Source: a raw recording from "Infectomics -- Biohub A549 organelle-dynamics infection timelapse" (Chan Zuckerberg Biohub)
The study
Live A549 human lung adenocarcinoma cells carrying fluorescent reporters are imaged in 3D over time on Mantis, a correlative label-free and light-sheet fluorescence microscope. With this marker there are three conditions, 81 fields each: uninfected (no virus or vehicle), dengue virus at MOI 5 and Zika virus at MOI 5.

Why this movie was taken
It is one of many fields collected to follow cells over time with and without virus; it was not chosen for what it shows and may be uneventful. This well received dengue virus, MOI 5. Left: fluorescence, green = CAAX-mScarlet (plasma membrane), magenta = H2B-IFP (nucleus). Right: label-free phase of the same field, one plane. No channel reports which cells are infected. 11 frames, 120 min apart, 5 h to 25 h after infection (taking the archive's 'hours post perturbation' as the first frame); 0.260 µm per pixel. Fluorescence is a projection that may not span the cells' whole depth, shown with gamma 0.7 and fixed contrast; the brightest parts can saturate. Bleaching, drift and focus are uncorrected. Fields of one well can overlap, so they are not independent replicates.

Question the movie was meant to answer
What, if anything, changes in the cells' membranes, nuclei and label-free appearance over this period after dengue virus is added?

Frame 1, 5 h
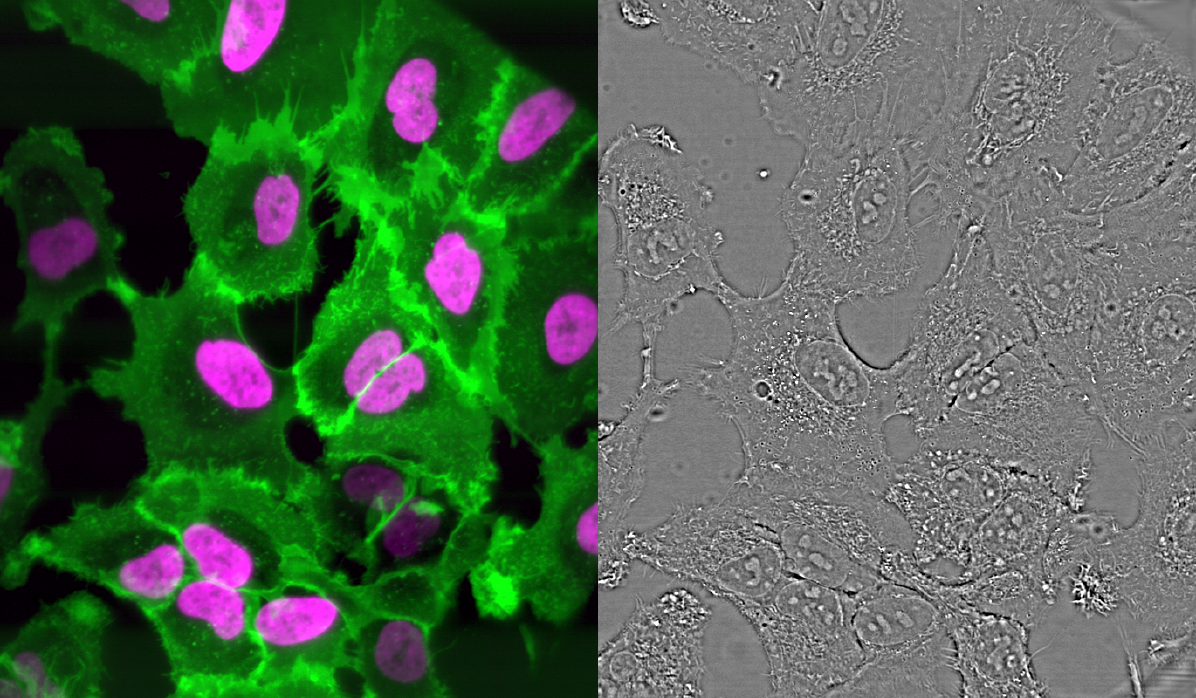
These are A549 cells, a lung adenocarcinoma line with alveolar epithelial features, which spread on the substrate, crawl, divide and form loose contacts with their neighbours. CAAX-mScarlet is lipid-anchored mainly to the inner face of the plasma membrane, so it reports cell outline, protrusions and contacts. H2B-IFP sits in nucleosomes and reports chromatin. Phase adds organelles, vesicles and nucleoli. From other work, dengue enters by endocytosis, fuses from acidified endosomes and copies its RNA on remodelled ER membranes, with progeny typically released from about half a day onward. The experiment asks whether that cytoplasmic programme eventually alters shape, adhesion, division or survival.

At 5 h the cells look healthy. They are flat and subconfluent, with cell-free gaps, membrane-rich edges bearing fine spikes, and thin strands bridging some gaps. Nuclei are smooth, oval to lobed, with interphase chromatin and distinct nucleoli; none is condensed or in mitosis. Two nuclei pressed against one bright shared border are probably recent daughters. Some nuclei carry much less H2B signal, most likely from uneven reporter expression or depth. Granules crowd around many nuclei, and one membrane-rich clump lacks a nucleus, perhaps cell remains. Neither identifies infection, which could still be at entry or early translation without visible signs.

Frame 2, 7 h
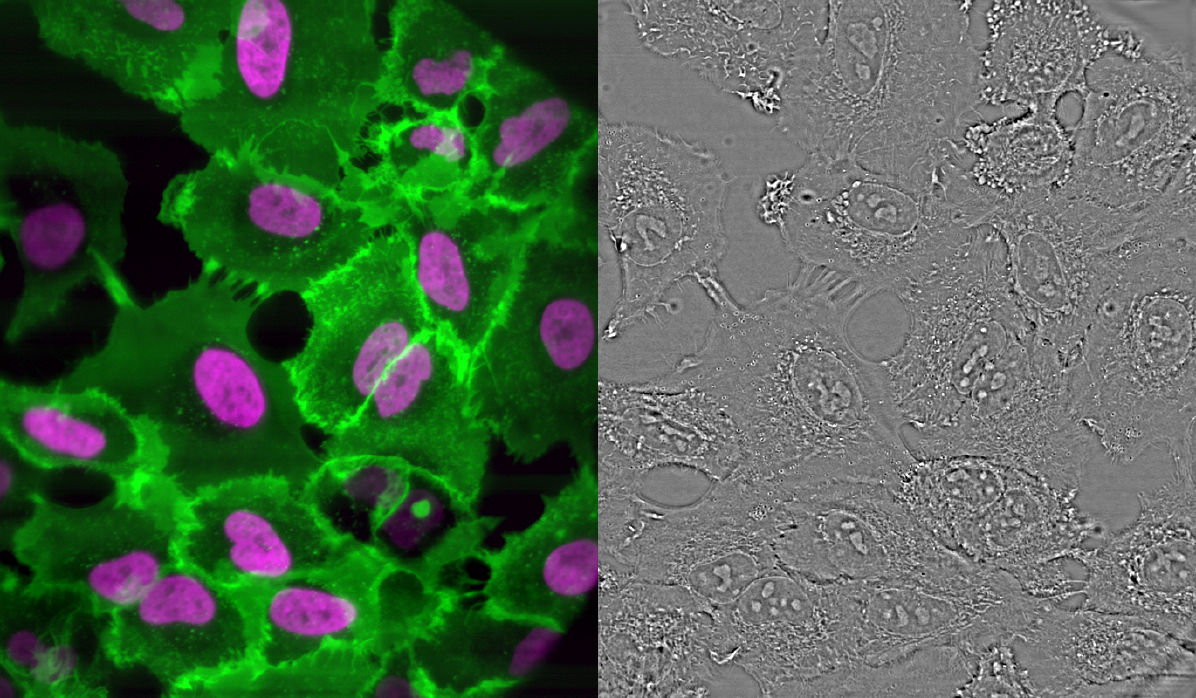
The monolayer is still proliferating and crawling. Near the upper edge, the cell that had one bilobed nucleus at 5 h has most likely divided: its nucleus of about 240 µm² has been replaced by two of roughly 140 and 105 µm², each in its own compact, granule-rich cell with a ruffled border. These look like daughters that have re-formed interphase nuclei but not yet flattened, although mitosis itself fell between frames. Division would mean that virus exposure has not blocked the cell cycle here.

Elsewhere, actin-driven spreading probably explains the broad, smooth lamella that the central cell has pushed into the gap, with membrane bridges still tethering it to neighbours. Another cell has crawled in from the adjacent side, and the lower four-cell cluster has loosened, so its nuclei lie farther apart. The nucleus-free clump has left its old position, consistent with loose remains. The CAAX-rich body over one H2B-poor nucleus is not new: a bright patch of similar size already lay there at 5 h and now looks rounder, perhaps internalised membrane or debris. None of these changes specifically indicates dengue.

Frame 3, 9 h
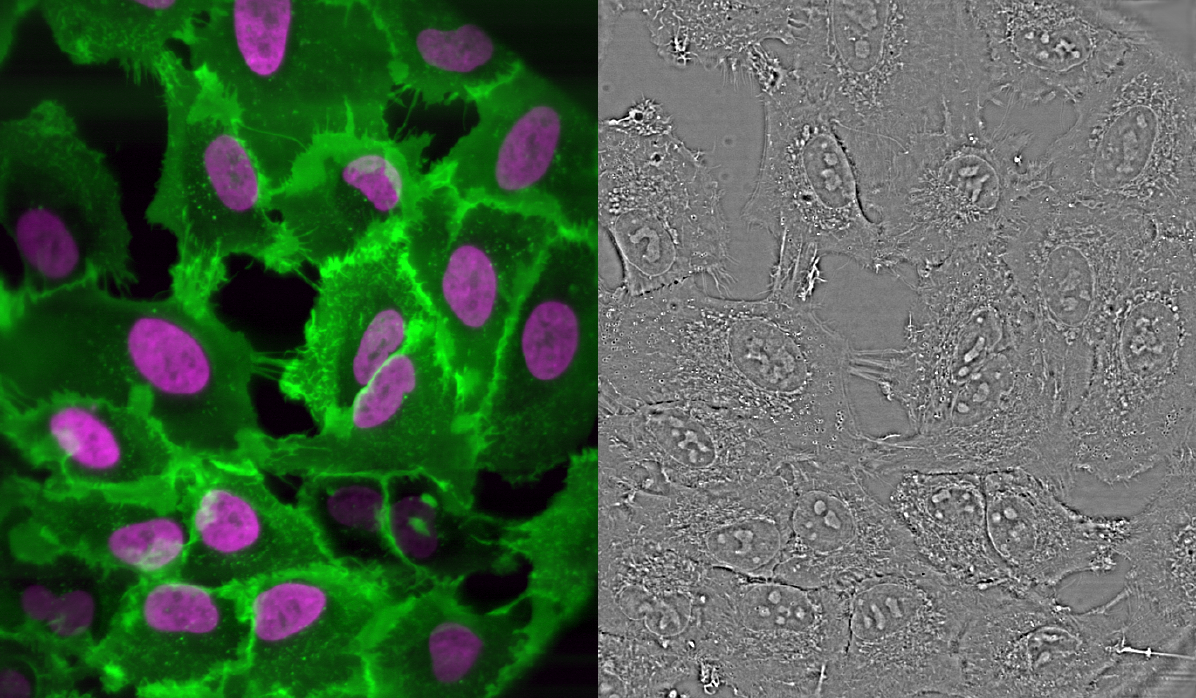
The cells are still migrating and settling, with no recognisable virus effect. The two compact cells near the upper edge have moved apart, flattened and lost their dense granular look, and their nuclei now appear broader. This is how daughters re-spread after mitosis, so it strengthens the earlier division reading.

The central cell has moved away from the neighbour holding the paired nuclei. Its body and nucleus shifted together while its rear withdrew, leaving several thin strands across an enlarged gap. These are probably retraction fibres, held by residual adhesions as actomyosin pulls the rear in. Meanwhile, spreading lower cells have closed the oval hole, so gaps are being redistributed rather than the sheet detaching.

The H2B-poor pair now shows a straight, CAAX-rich border between its nuclei, consistent with two adjoining cells. Nuclei remain in interphase with clear nucleoli. Dengue could be replicating on the ER already, but neither reporter would show that directly.

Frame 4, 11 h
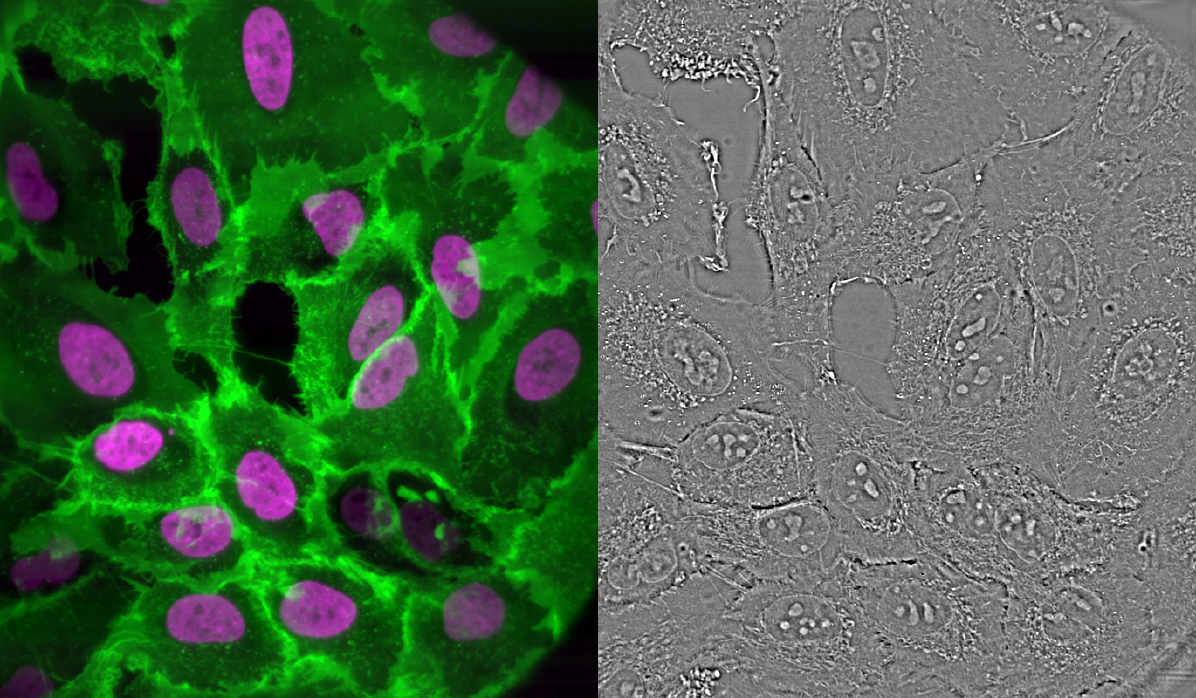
The cells are still mainly migrating, and their movements redistribute and partly close the gaps. The central cell has crawled farther from the paired nuclei. A neighbour above has pushed its fringed lamella down through the space it left, dividing the gap, with one thin membrane strand still crossing. Rac/Arp2/3-driven actin assembly probably powers such spreading. Gaps beside the lower pair and near the upper daughters have also closed.

Just below, the H2B-bright cell has pulled in and become compact, trailing straight retraction fibres. Its nucleus covers about a tenth less area and its chromatin signal is more concentrated, but nucleoli persist, so it is not in mitosis; contraction is the likelier cause. A small H2B-positive dot now lies clear of this nucleus. A dimmer dot already sat against its edge at 7 and 9 h, so it is probably a pre-existing micronucleus from earlier chromosome missegregation, known in A549 lines without virus.

The H2B-poor pair carries several CAAX-rich bodies, possibly internalised or folded membrane, while its nucleoli look normal. This cannot be assigned to dengue, and no cell is visibly dying.

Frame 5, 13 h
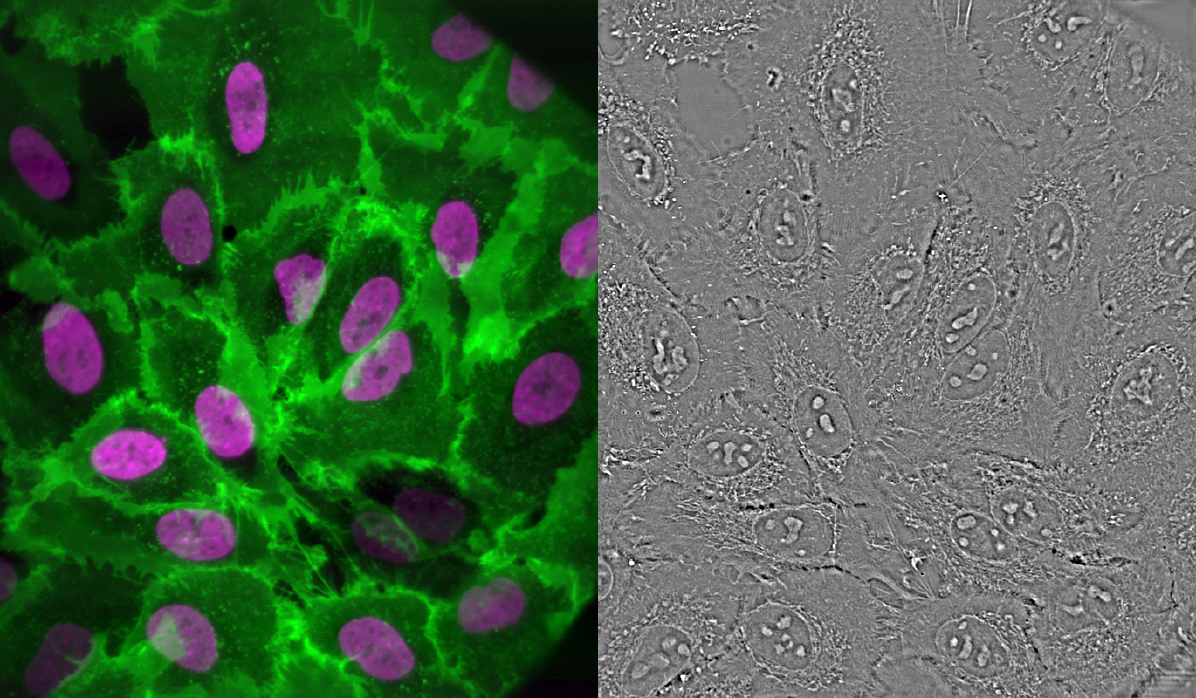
The cells have spread into almost all of the remaining free space, making the layer nearly continuous. The central gap closed mainly because the cell below it crawled in: its nucleus moved up with the body, a broad lamella now fills the former hole, and fibres and small openings mark the trailing side. Cells around the upper gap have also advanced, leaving only a remnant. Actin-driven protrusion at free edges probably powers this closure.

The H2B-bright cell has re-spread, so its earlier contraction was reversible, and a faint H2B dot still touches its nucleus, consistent with a persistent micronucleus. Above the closed gap, one nucleus has become wedge-shaped against its neighbour's border, probably through crowding or cytoskeletal tension.

The H2B-poor pair shows no discrete bright CAAX-rich bodies in this frame. They may have dispersed or moved out of the projected depth, and one frame cannot tell which. Nucleoli remain distinct, and no cell is mitotic or dying. Dengue may be replicating, but spreading and adhesion remain intact.

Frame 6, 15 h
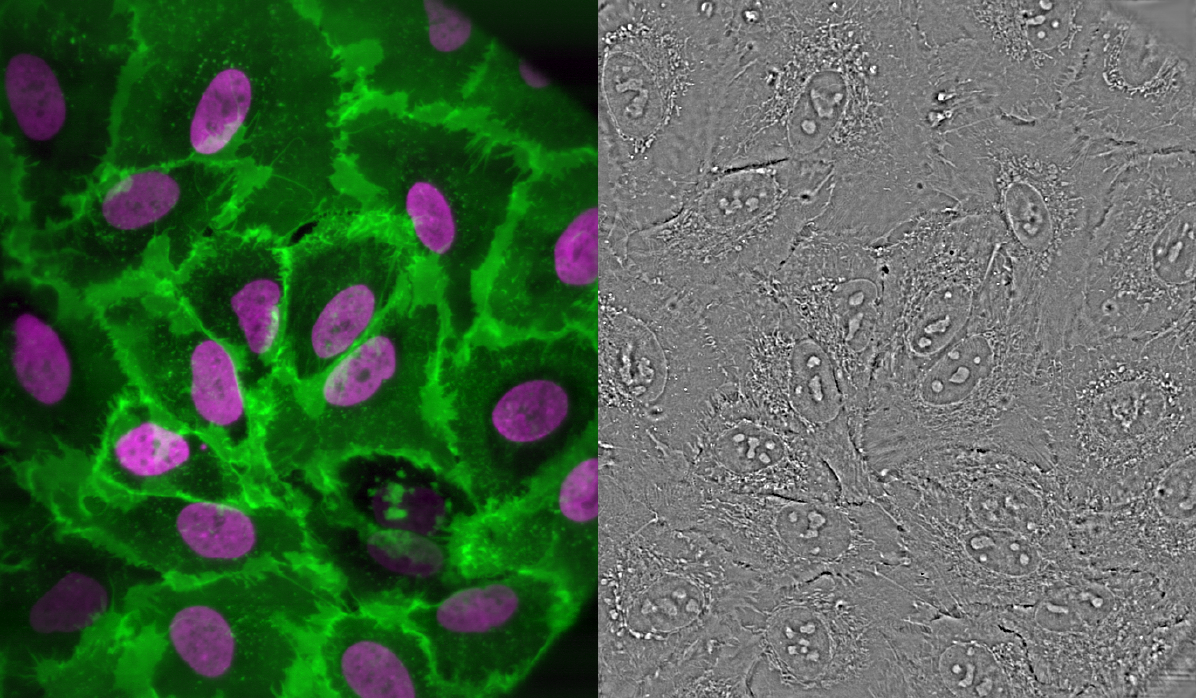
The cells have closed the upper gap and are now remodelling contacts more than filling space; only slit-like openings remain between them. The cell below that former gap has shifted sideways, and its nucleus has turned almost crosswise. It leaves long, fine membrane threads over the vacated area, probably retraction fibres. Around the wedge-shaped nucleus, ragged overlapping edges have given way to straighter, continuous CAAX-rich borders, and the neighbouring nucleus has lengthened with one side flat against such a border. Tension along these contacts, together with crowding, probably causes this; one frame cannot show whether the contacts are stable.

The H2B-bright cell's small dot again lies clear of its nucleus, as at 11 h, which strengthens the micronucleus reading.

Discrete CAAX-rich bodies are again visible over and beside one nucleus of the H2B-poor pair. The cell may repeatedly form internal or folded membrane, or the same bodies may move in and out of the projected depth. Nucleoli look normal there, and no cell is mitotic or dying. A dengue effect remains unproven.

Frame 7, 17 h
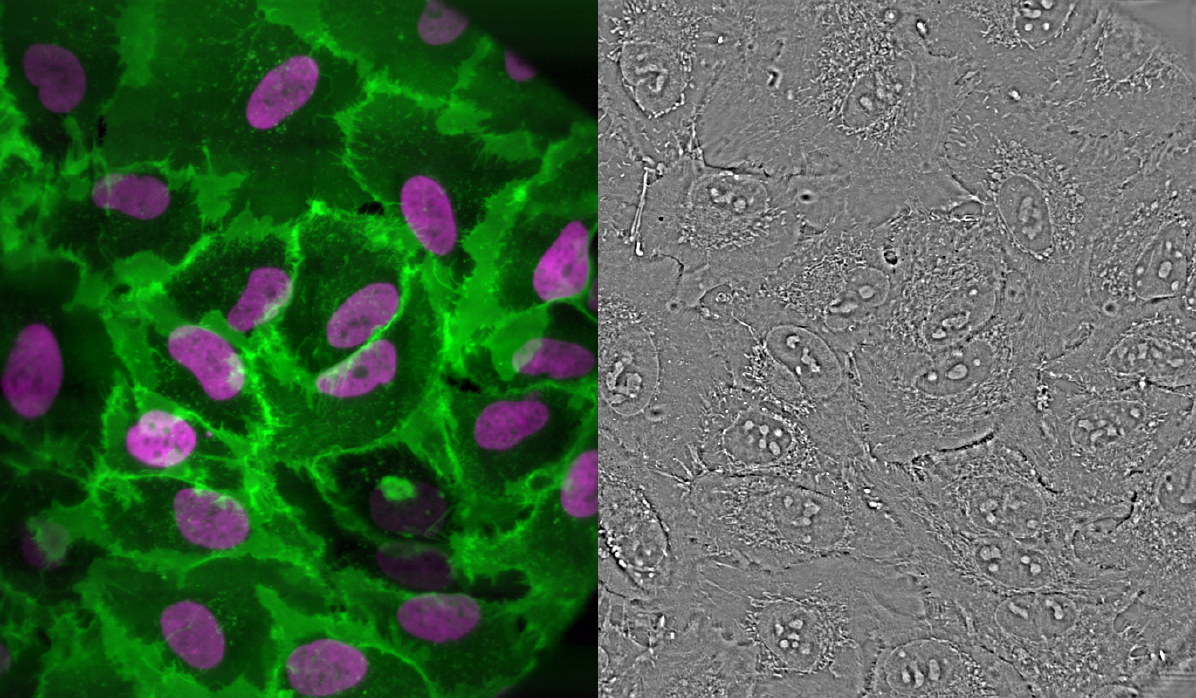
The cells keep sliding past and over one another within a nearly continuous layer. The wedge-shaped nucleus has become bean-shaped and turned toward its neighbour, whose nucleus is now indented too. The straight border between these cells has given way to broad, ragged CAAX-rich overlap, so that contact was short-lived. A fringed membrane edge also crosses the lower of the paired nuclei, probably a neighbour's lamella. Cytoskeletal forces and crowding likely bend these nuclei; their chromatin remains in interphase.

At the right side an additional interphase nucleus has appeared, most likely in a cell crawling into view, although an unseen division is possible. The H2B-bright cell keeps its small separate dot.

In the H2B-poor pair, the scattered CAAX-rich bodies are now replaced by one compact patch over the same nucleus. They may have clustered or fused, perhaps through endosomal traffic, but two hours between frames cannot show that. Nucleoli persist, no cell is dying, and nothing specifically indicates dengue.

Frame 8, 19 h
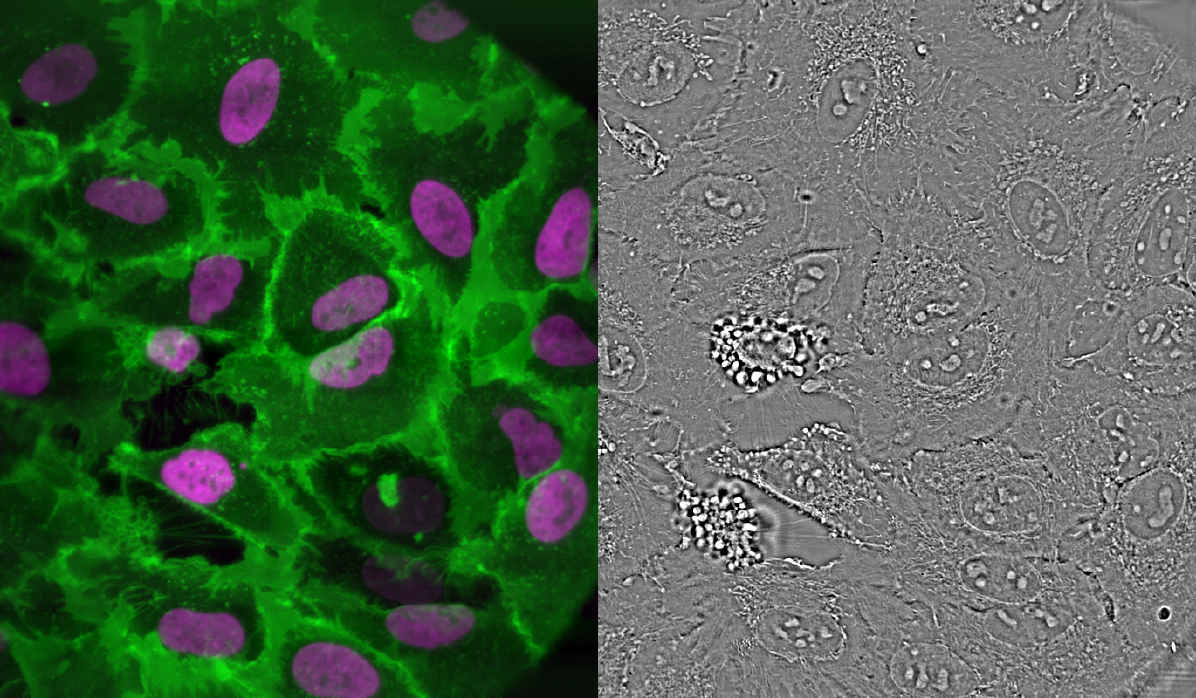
Two neighbouring cells have abruptly lost their flat shape and are blebbing, probably dying: the first clear break from migration and spreading. Around each, phase shows a dense mass of round vesicles, and CAAX-mScarlet outlines them as membrane-bounded blebs. The upper cell, probably the one whose nucleus was indented at 17 h, now has a rounder nucleus of about half the area (roughly 250 to 125 µm²) and less than half the H2B signal. The lower mass shows no matching H2B signal; it is probably the cell beneath the H2B-bright one, its nucleus lost or outside the projected depth.

Both collapses opened gaps crossed by retraction fibres, so adhesion failed incompletely. Actomyosin pressure detaching membrane from cortex would produce such blebs, as in caspase–ROCK1-driven apoptosis, but the nucleus is not fragmented and necrotic death remains possible. The H2B-bright cell between them stays intact with its dot, though narrower.

Dengue could be the cause, but 19 h is early: other work saw no obvious change in A549 cells 28 h after dengue at MOI 5 and inferred little death (PMC3966871), and prominent death at 48 h (PMC3817122). Light damage or spontaneous death could look the same. Most neighbours keep interphase nuclei and spread bodies.

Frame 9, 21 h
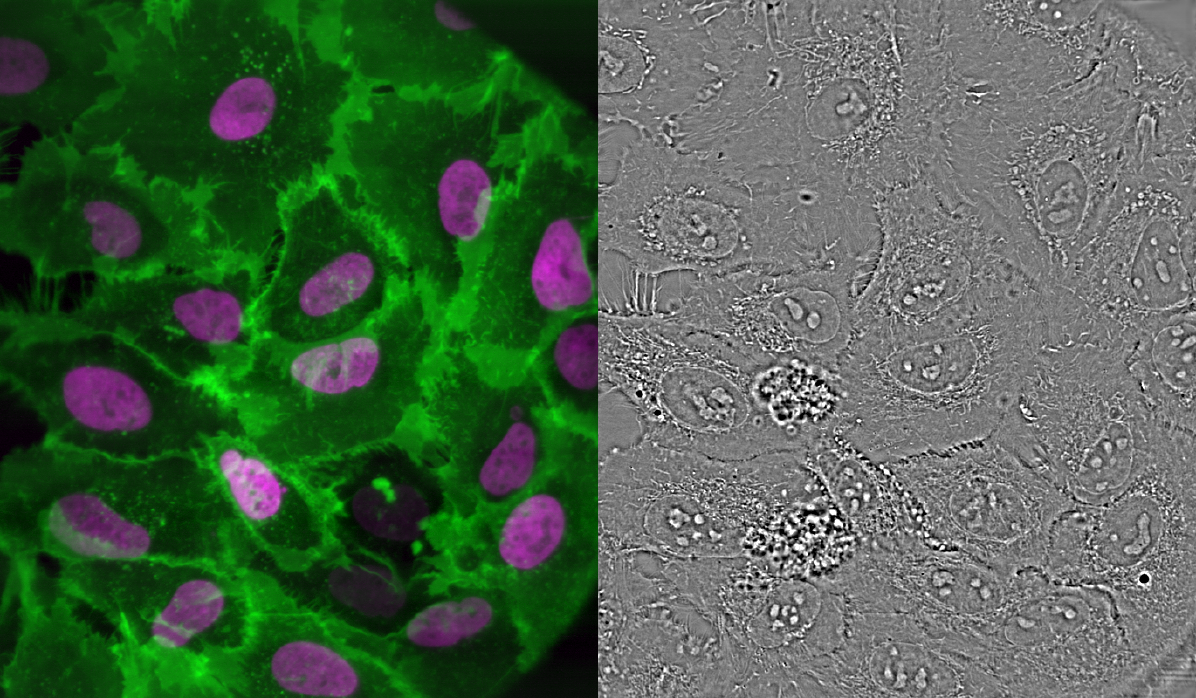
The living cells have closed both wounds left by the collapses, so the layer can still repair itself. The large-nucleus cell has crawled back from the left edge beside the upper dead cell, its nucleus advancing by about 20 µm, and lamellae from it and its neighbours now meet as ragged CAAX-rich overlaps where bare substrate lay. A second cell has entered from the same side beside the lower corpse and helps cover that wound. The broad lamellae and moving nuclei favour crawling; without an actin or myosin reporter, a purse-string cannot be excluded. In other sparse epithelia, neighbours likewise crawl under dying cells with little purse-string (PMC7810754).

Both dying cells have become compact, finely granular remnants in phase. Neither shows a matching nucleus or clear CAAX-lined blebs, and intact cells occupy the same areas. The corpses were probably lifted above the layer, out of the projected depth, though lysis could also have dispersed their reporters. No fragmented chromatin is visible to establish apoptosis.

Between them, the H2B-bright cell has turned and narrowed; its nucleus bulges at one end, probably from squeezing, but its chromatin is not collapsed. No further cell has begun blebbing, so death remains local, and its link to dengue is unproven.

